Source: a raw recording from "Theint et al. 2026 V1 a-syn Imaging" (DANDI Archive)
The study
Lewy body dementias involve alpha-synuclein aggregates in cortical neurons and impaired visual perception. The authors inject primary visual cortex (V1) of Thy1-jRGECO1a mice with alpha-synuclein pre-formed fibrils, which seed aggregates, or a control solution, then image the awake mice through a cranial window over the following months.

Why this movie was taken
It is one of many recordings collected to compare spontaneous and visually evoked activity. Mouse 408, awake and head-fixed, 4 months after injection, V1 at 112 µm depth; which injection it got is not stated. Left: jRGECO1a fluorescence, brighter when neurons and their processes fire; it does not report aggregates. Right: same field, dF/F above each pixel's 30th percentile in this clip, black 0% to white +82%; fine flickering grain is photon noise. By protocol, gratings drifting in one of 8 directions were shown to the opposite eye for 1 s, with 3 s gray between; onsets and directions are not in the file. The clip covers 59.6 s of a longer recording, 150 frames, 0.4 s apart, each averaging 4 raw frames. Pixels 1.1 µm. Frames were rigidly aligned; motion in depth remains, bleaching is uncorrected, smoothing blurs fine detail, and orientation may be rotated or mirrored.

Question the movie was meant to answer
Which cells or processes in this field change in fluorescence during grating viewing, when, and how strongly?

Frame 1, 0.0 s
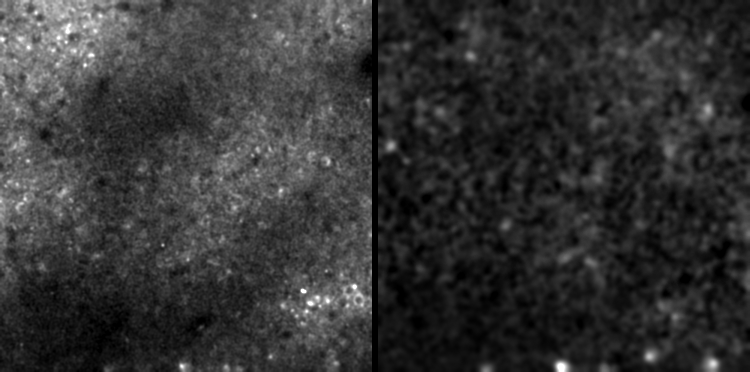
This is a patch of mouse V1 near the layer 1–layer 2/3 border, where pyramidal cell bodies sit in a felt of dendrites and axons. Thy1 drives jRGECO1a mainly in excitatory neurons. When they spike, calcium enters through voltage-gated channels and the sensor brightens, then fades; in Thy1-jRGECO1a lines the somatic signal halves in about 110–180 ms (PMC6181368), so a 0.4 s frame shows bursts, and a short burst may fill only one. In healthy V1, many such cells fire for a preferred grating direction, against spontaneous and arousal-linked activity. The recordings ask whether seeded alpha-synuclein pathology changes this; this mouse's injection is unknown.

The network is not at rest: the neuropil is about 12% above its baseline, 15% on the side of the dark, possibly vascular gap at the field margin, so many dendrites and axons probably carry raised calcium together. Small ring-like somata cluster near one corner, their nuclei dark because this line's sensor carries a nuclear export signal (PMC6181368). Most of that bright cluster has little dF/F, so its brightness mainly reflects expression, resting calcium or sensor stored in lysosomes, which occurs in these lines (PMC6181368). The broad dim zones may lie beneath surface vessels. A few soma-sized spots rise above the neuropil near the gap and, most strongly, beside the margin by the dark zone. Some of those are cut by the edge, where motion could contribute, but one lies about 18 µm inside and is a good candidate for firing. No grating onset can be inferred yet.

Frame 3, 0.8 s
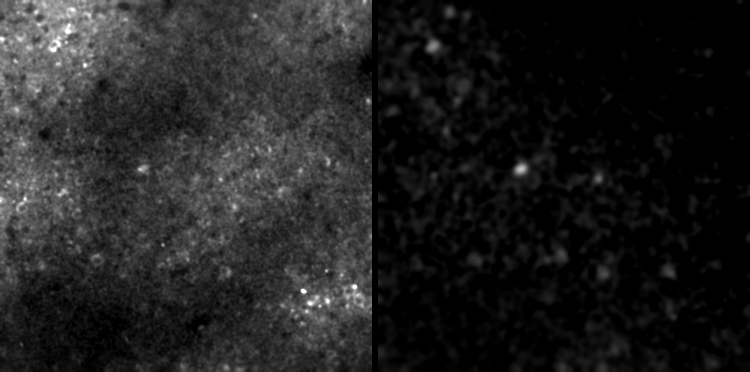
One neuron near the centre of the field is probably starting to fire. Its soma-sized spot is near baseline at first, rises at 0.4 s and is the strongest signal by 0.8 s, when the cell also stands out in raw fluorescence. Such a stepwise climb fits calcium building up over a short burst of spikes. A second, weaker spot beside it stays raised over the same frames, and two more appear at 0.8 s in the bright patch at the opposite corner from the cluster of ring-like somata.

Meanwhile the shared neuropil activity stops: its signal falls within one frame from about 12% above baseline to near it, most deeply around the vascular gap, where the earlier spots fade too. With a sensor that halves in under 0.2 s, the end of a common input is enough to explain so quick a fall. The somata keep the same pattern and sharpness, so there is little sign that the focal plane moved. The brightest spot at the dark-zone margin is still raised at 0.4 s, after the neuropil has gone, as expected if it fired rather than merely shifted. Sparse firing like the central neuron's could be spontaneous or grating-driven.

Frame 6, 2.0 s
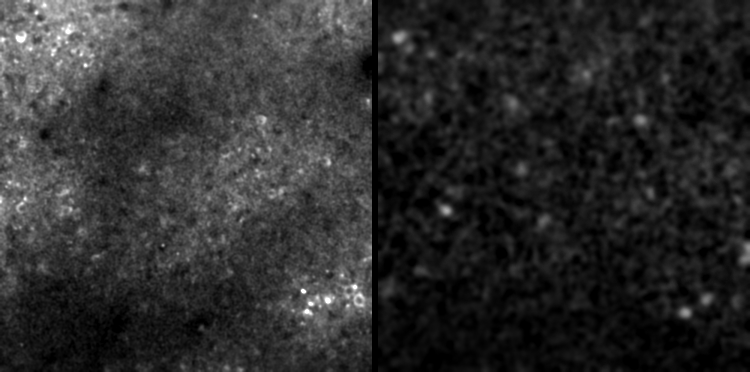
The central neuron's brief burst has ended: its calcium signal falls sharply by 1.2 s and stays weakly raised through 2.0 s. The sensor empties faster than that, so the lingering signal suggests occasional further spikes rather than slow clearance alone. The weaker spot beside it is gone by 1.2 s, so it is poor evidence for a second burst. One spot in the bright corner patch lasts to 1.2 s, then fades.

Different cells then brighten. The clearest is a soma on the bright patch's side of the field, which climbs from 1.2 s to its peak at 2.0 s. A ring-shaped soma between the centre and the vascular gap, faint at 1.6 s, also stands out at 2.0 s, as do another ring in the bright patch and two in the ring-like cluster. Diffuse neuropil signal, lowest at 1.2 s, rises to about 8% above baseline by 2.0 s, including around the gap. Shared synaptic input, from vision or arousal, could do this. The localised rises above the neuropil are the better candidates for firing; a grating response remains unproven.

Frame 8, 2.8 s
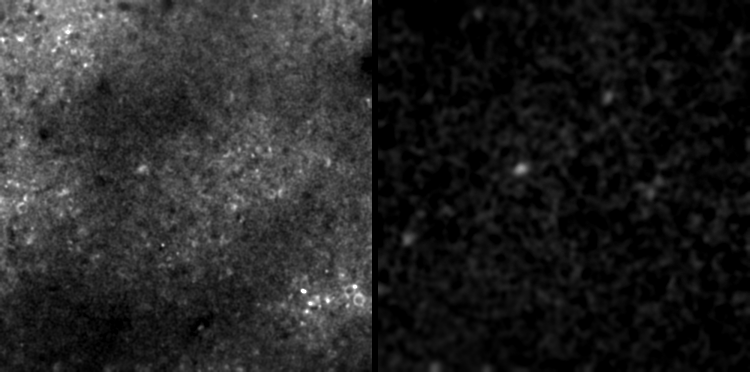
The central neuron probably fires again, its second burst in this clip. Its soma, weakly raised through 2.0 and 2.4 s, jumps by 2.8 s to the strongest signal in the field and also brightens in raw fluorescence. Surrounding neuropil is flat over that step, so a field-wide brightening cannot explain the rise.

The cells that stood out at 2.0 s have mostly stopped. The ring between the centre and the gap and the pair in the ring-like cluster drop to near baseline by 2.4 s, while the soma on the bright patch's side fades more gradually through 2.8 s. Neuropil halves over the same step. Losses within one frame are expected of this fast sensor once firing stops, and the unchanged pattern of the remaining somata gives no clear sign of a focus shift, although a single bright frame still cannot exclude one for any one ring.

A few weaker soma-sized spots at 2.8 s, mostly lasting one frame, are uncertain. One neuron active while its neighbours stay quiet fits sparse spontaneous firing or a selective grating response; neither can be assigned yet.

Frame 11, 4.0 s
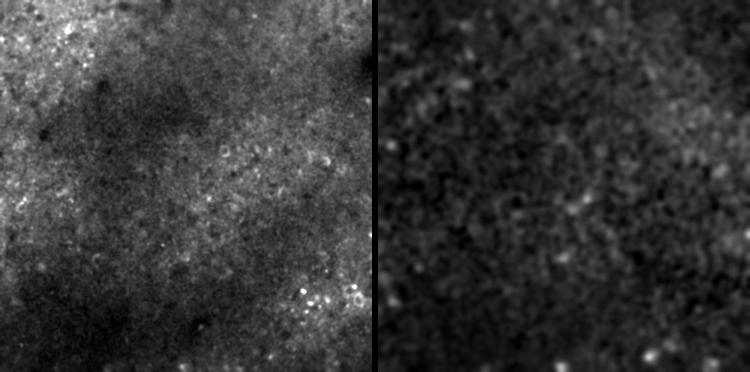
A wave of shared activity now crosses the field. Neuropil is rising at 3.2 s, peaks at 3.6 s at about 15% above baseline and is still high at 4.0 s, strongest throughout on the vascular-gap side. That spread fits many axons and dendrites driven together, by visual input or arousal.

A few cells rise with it. Two soma-sized spots beside the margin by the dark zone climb at 3.2 s, peak at 3.6 s, nearly doubling in fluorescence or more, and are dimming by 4.0 s. One is cut by the edge, but the other lies wholly inside the field, and a third, on the bright patch's side, follows the same course. This rise and fall fits a burst and calcium clearance. These spots were also raised at 0.0 s, during the earlier neuropil peak, so they may share its drive. At the margin nearest the ring-like cells, one spot flashes at 3.2 s and a different one brightens at 3.6–4.0 s.

The central neuron does the opposite, losing its second burst by 3.2 s as the neuropil rises. A soma near the vascular gap flashes strongly at 3.2 s only, which could be a brief burst or a passing focus change. The two neuropil peaks lie about 4 s apart, as trials would, but two cannot establish a rhythm.

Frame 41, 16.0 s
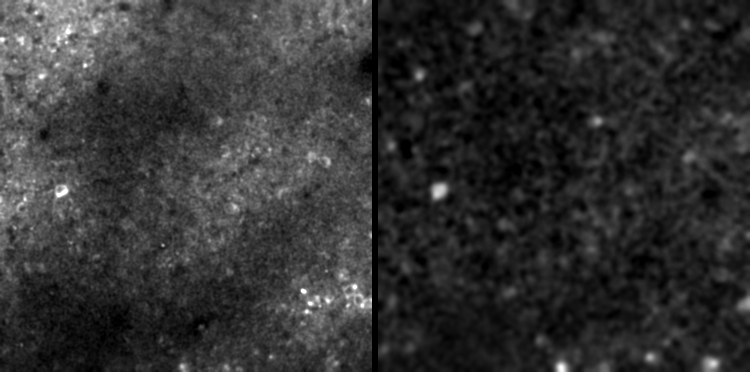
The network now shows a clear rhythm: neuropil peaks at 7.6, 11.6 and 15.6 s, each time falling to near baseline within two frames or less. The 4 s spacing matches the trial cycle, so trial locking is likely. The spots beside the dark-zone margin and the one on the bright patch's side rise with every wave and decay after it. Cells that respond on each cycle, two of them clear of the edge, fit reliable visual drive better than motion, for the somata keep their places and sharpness.

Other neurons fire between the waves. The central neuron is active near 5.2 s and again from 12.4 to 13.6 s. In the ring-like cluster, one soma is near the top of the scale at 4.4–5.2 s, another is raised at 12.4–13.2 s, and a third at the cluster's edge fires near 6.4, 10.4 and 13.2–13.6 s. A soma just beside the vascular gap brightens at 14.0 s. These bursts show that bright resting cells can be active too.

At the end a neuron on the bright patch's side is weakly raised at 15.6 s and by 16.0 s is the strongest signal away from the margins, with a bright raw ring. It fires within a wave, unlike most of these cells, so a grating response is possible, though one event cannot show it.

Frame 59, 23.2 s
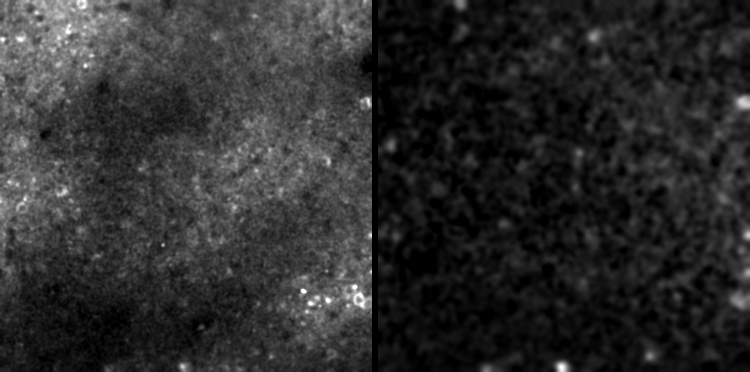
Different neurons fire at different points of the roughly 4 s cycle. As the neuropil wave rises to about 16% above baseline at 19.2–20.0 s, a soma between the centre and the vascular-gap margin is bright from 19.2 s and fading by 20.0 s. The spots beside the dark-zone margin and on the bright patch's side respond again and dim over the next second or so, outlasting the neuropil, as calcium in briefly active cells would. Their repeated response makes visual drive likely, though stimulus-linked arousal could act too.

Once the wave has passed, other cells take over. The central neuron is raised at 20.4–21.2 s, again just after a wave, as near 5.2 and 12.4–13.6 s. Near the bright patch's side, a neuron absent at 20.8 s peaks at 21.2 s and is fading at 21.6 s. A cell in the bright patch is raised at 21.6–22.4 s. A soma just beside the gap climbs from 21.6 s, peaks at 22.8 s and declines by 23.2 s as neuropil rises, so shared brightening cannot explain it, though it is cut by the margin.

The 16.0 s neuron is quiet through most of this wave. Firing in one wave and not the next fits direction selectivity or trial-to-trial variability. Which phase is the grating remains unknown.

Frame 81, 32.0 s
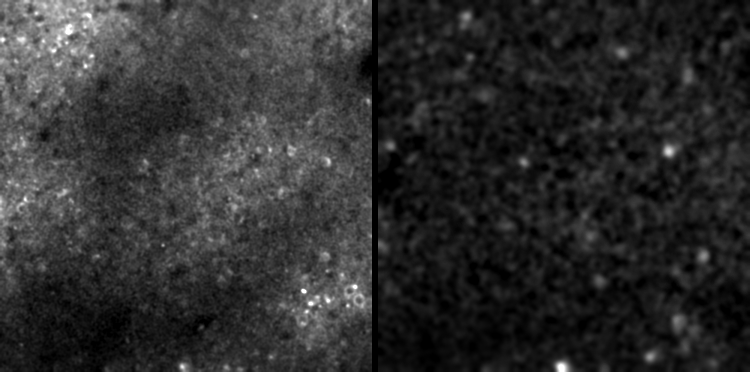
Two kinds of activity alternate: shared waves near 23.6, 27.6 and 31.6 s, and scattered neurons firing between them. The spots beside the dark-zone margin rise in each wave. At 28.0 s two somata also shine, one on the bright patch's side and one just above the centre beside the dim zone. The first is the neuron that fired at 16.0 s, again inside a wave, and it skipped the intervening waves or nearly so. At 32.0 s the soma between the centre and the vascular gap that fired at 19.2–20.0 s becomes bright, also inside a wave. Repeats at one phase, on only some cycles, are what direction-selective cells would show, but directions are unknown.

Between waves, the soma beside the gap fires at 24.8–26.0 s and more weakly at 29.6–30.8 s. The central neuron is raised on and off from 24.8 to 26.4 s and again at 28.8 s. A cell within the ring-like cluster reaches the top of the scale at 25.2 s and fades, one at its edge is raised at 26.8–27.2 s, and another edge cell peaks at 30.4 s and fades by 31.2 s. A soma near the centre is raised at 30.0–30.8 s.

Neuropil falls within one frame at 28.4 s but recovers more gradually, over roughly a second, to 31.6 s. Such asymmetry is hard to explain by an on–off light leak; rhythmic synaptic input is more likely. The grating phase is still unknown.

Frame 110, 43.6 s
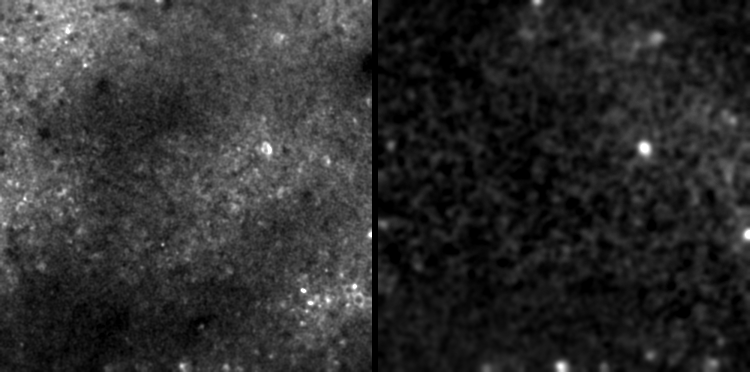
Several neurons give their largest bursts in this stretch, mostly one at a time. The soma beside the vascular gap climbs from 33.6 s and peaks at 34.4 s, more than doubling its fluorescence while neuropil is near its lowest, its biggest event so far. A neuron between it and the ring-like cluster is active at 34.4–36.0 s. A bright cell in the cluster saturates the dF/F scale from 38.0 to 39.2 s, so a cell with high resting fluorescence can still be strongly active. The central neuron is raised at 32.4–33.2 s, again after a wave.

At 43.6 s a neuron between the centre and the gap fires. Its soma is barely raised at 43.2 s, then also reaches the top of the scale, about +82% or more, with a bright raw ring. The neuropil rises far less and neighbouring cells do not follow, so shared brightening cannot explain it, though focus may contribute. It is a different cell from the 32.0 s neuron nearby, and it stayed near baseline in earlier waves.

One soma on the gap's side rises at 39.6 s, peaks at 40.0 s and is faint by 40.8 s. A ring-like cluster cell is bright at 40.8 s, and the soma beside the gap is weakly active at 42.0–42.4 s.

Neuropil peaks near 35.6, 39.6 and 43.6 s, and the dark-zone margin cells rise each time. The 4 s rhythm has kept its phase, so trial locking is very likely, though the grating phase remains unproven.

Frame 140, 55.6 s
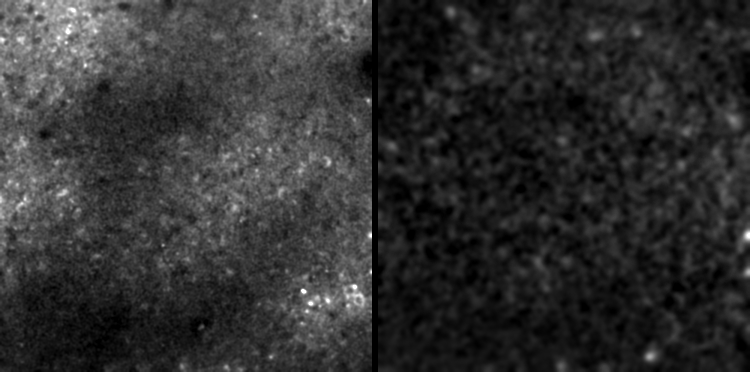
Activity is still sparse, and the 43.6 s neuron, dimming at 44.0 s, is back at baseline and silent in the waves near 47.6, 51.6 and 55.6 s. If its burst was evoked, the cell does not respond in every trial, as expected of direction selectivity or trial-to-trial variability.

The largest interior burst comes from a soma at the field side opposite the dark zone, about 20 µm from the margin. It rises at 46.0 s, peaks at 46.8 s, fades by 47.6 s and fires again at 51.6 s. An edge cell of the ring-like cluster climbs from 46.0 s to its peak at 47.2 s and is active once more at 50.4–50.8 s. At 51.6 s, inside a wave, a neuron on the bright patch's side reaches the top of the scale.

At 52.0 s several somata between just above the centre and the vascular gap light up together with sharp raw rings, including the neuron that fired at 19.2 and 32.0 s. Shared firing is possible, but they lie in one narrow row and most are gone by 52.8 s, so a brief movement while those lines were scanned is also possible. Later, while neuropil is low, the soma just above the centre is weakly raised at 53.2–54.0 s and one on the gap's side peaks at 54.4 s.

Neuropil keeps its 4 s phase, and the dark-zone margin cells again rise in every wave. That regularity supports trial-locked input.

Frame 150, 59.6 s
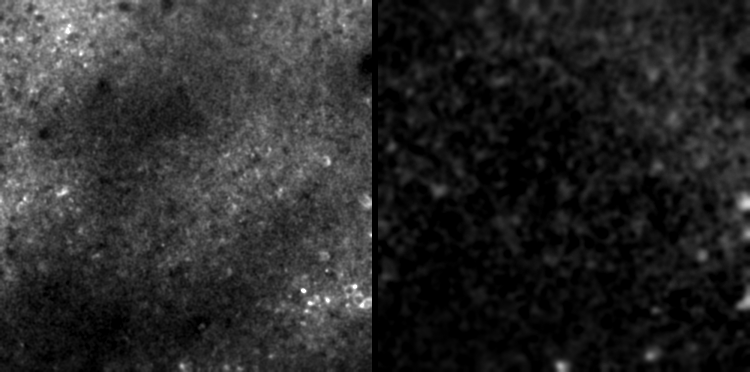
Single neurons keep taking turns firing while the neuropil is low. The central neuron is weakly raised at 56.4–57.2 s, again after a wave, when neuropil is darkest, and is lost by 57.6 s. Another soma, between the bright patch and the dim zone, peaks at 57.6 s and is faint by 58.4 s. One just above the centre is raised at 58.4–58.8 s. An edge cell of the ring-like cluster strengthens over the same frames to the interval's strongest interior signal, then is gone by 59.6 s, as in several earlier cycles when it fired shortly before a wave. These local rises fit brief bursts and calcium clearance.

By 59.6 s neuropil has risen again, on the 4 s phase: about 11% on the vascular-gap side but 3% in the bright patch and dark zone. The dark-zone margin cells rise with it. A uniform light leak would not give that pattern; local synaptic input would. The clip thus ends with sparse, cell-specific activity and a neuropil rhythm that is very probably trial-locked. A visual response is the likeliest source of the rhythm and of the cells that follow it, but without stimulus times no single burst can be tied to a grating, nor any of it to alpha-synuclein.

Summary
In V1, Thy1-labelled excitatory neurons fire, calcium enters, and jRGECO1a brightens and fades within a few tenths of a second. Over 59.6 s this network showed a strict 4 s neuropil rhythm with sparse, cell-specific bursts on top. Neuropil was already high at 0.0 s, then peaked near 3.6, 7.6, 11.6 s and so on, by 9–16% across the field, most on the vascular-gap side, and fell back quickly, often within one 0.4 s frame. Two spots beside the dark-zone margin and one on the bright patch's side rose in every wave. Other cells fired mainly between waves: the central neuron repeatedly until 33 s, a soma beside the gap near 14, 23, 25, 30, 34 and 42 s, and several cells of the ring-like cluster. High resting brightness therefore neither marked active cells nor excluded activity. The somata kept their places to about 0.2 µm and showed no focus change in step with the rhythm, although a few one-frame rings remain uncertain.

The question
Partly answered. Onsets and directions are missing, but the 4 s period carried 57% of the field's brightness variance here, against 2% in a black-screen recording of the same mouse two months later. In this and three other grating recordings the rise centred 0.3–0.8 s into the 4 s cycle counted from the recording's start. If recordings began with a grating, gratings ran at about 3–4 s, 7–8 s and so on in this clip, inside the neuropil waves; this is an inference. The likeliest grating responses are then the neuropil, the three reliable spots (about +40 to +80% on average over their surroundings) and neurons firing only in some waves: one at 16.0 and 28.0 s, one at 19.2, 32.0 and 52.0 s, and one at 43.6 s (about +82% or more). Direction tuning and any effect of alpha-synuclein cannot be judged.

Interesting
1. Cells kept different places in the cycle. The central neuron fired mostly in the 2 s after a wave and almost never within one, while a cluster-edge cell (6.4, 10.4, 22.4, 34.8, 47.2, 58.8 s) usually fired shortly before the next. Stimulus offset, arousal or recovery from inhibition could do this. The phase preferences are fairly certain, their causes are not. Stimulus times, running and pupil records would test this.

2. Neuropil rose about 17% on the gap side but 8% in the bright patch, and the raw rise differed several-fold across the field. Additive screen light should be uniform, so it cannot be the main cause. Drifting gratings do drive neuropil in mouse V1 more reliably than nearby cells (PMC5519560). Uneven retinotopic drive is possible, with moderate confidence; mapping retinotopy would test it.

3. The margin spots behave like responsive structures rather than movement artefacts: they rose in each of 14 complete cycles, outlasted the neuropil, and two of the three lie 14–18 µm inside the field. They are only about 6–8 µm wide, so they could be small or partly focused somata, or thick processes. Confidence is fairly high that they are cycle-locked, lower that vision drives them. A structural label and fast volumetric imaging would settle their identity.

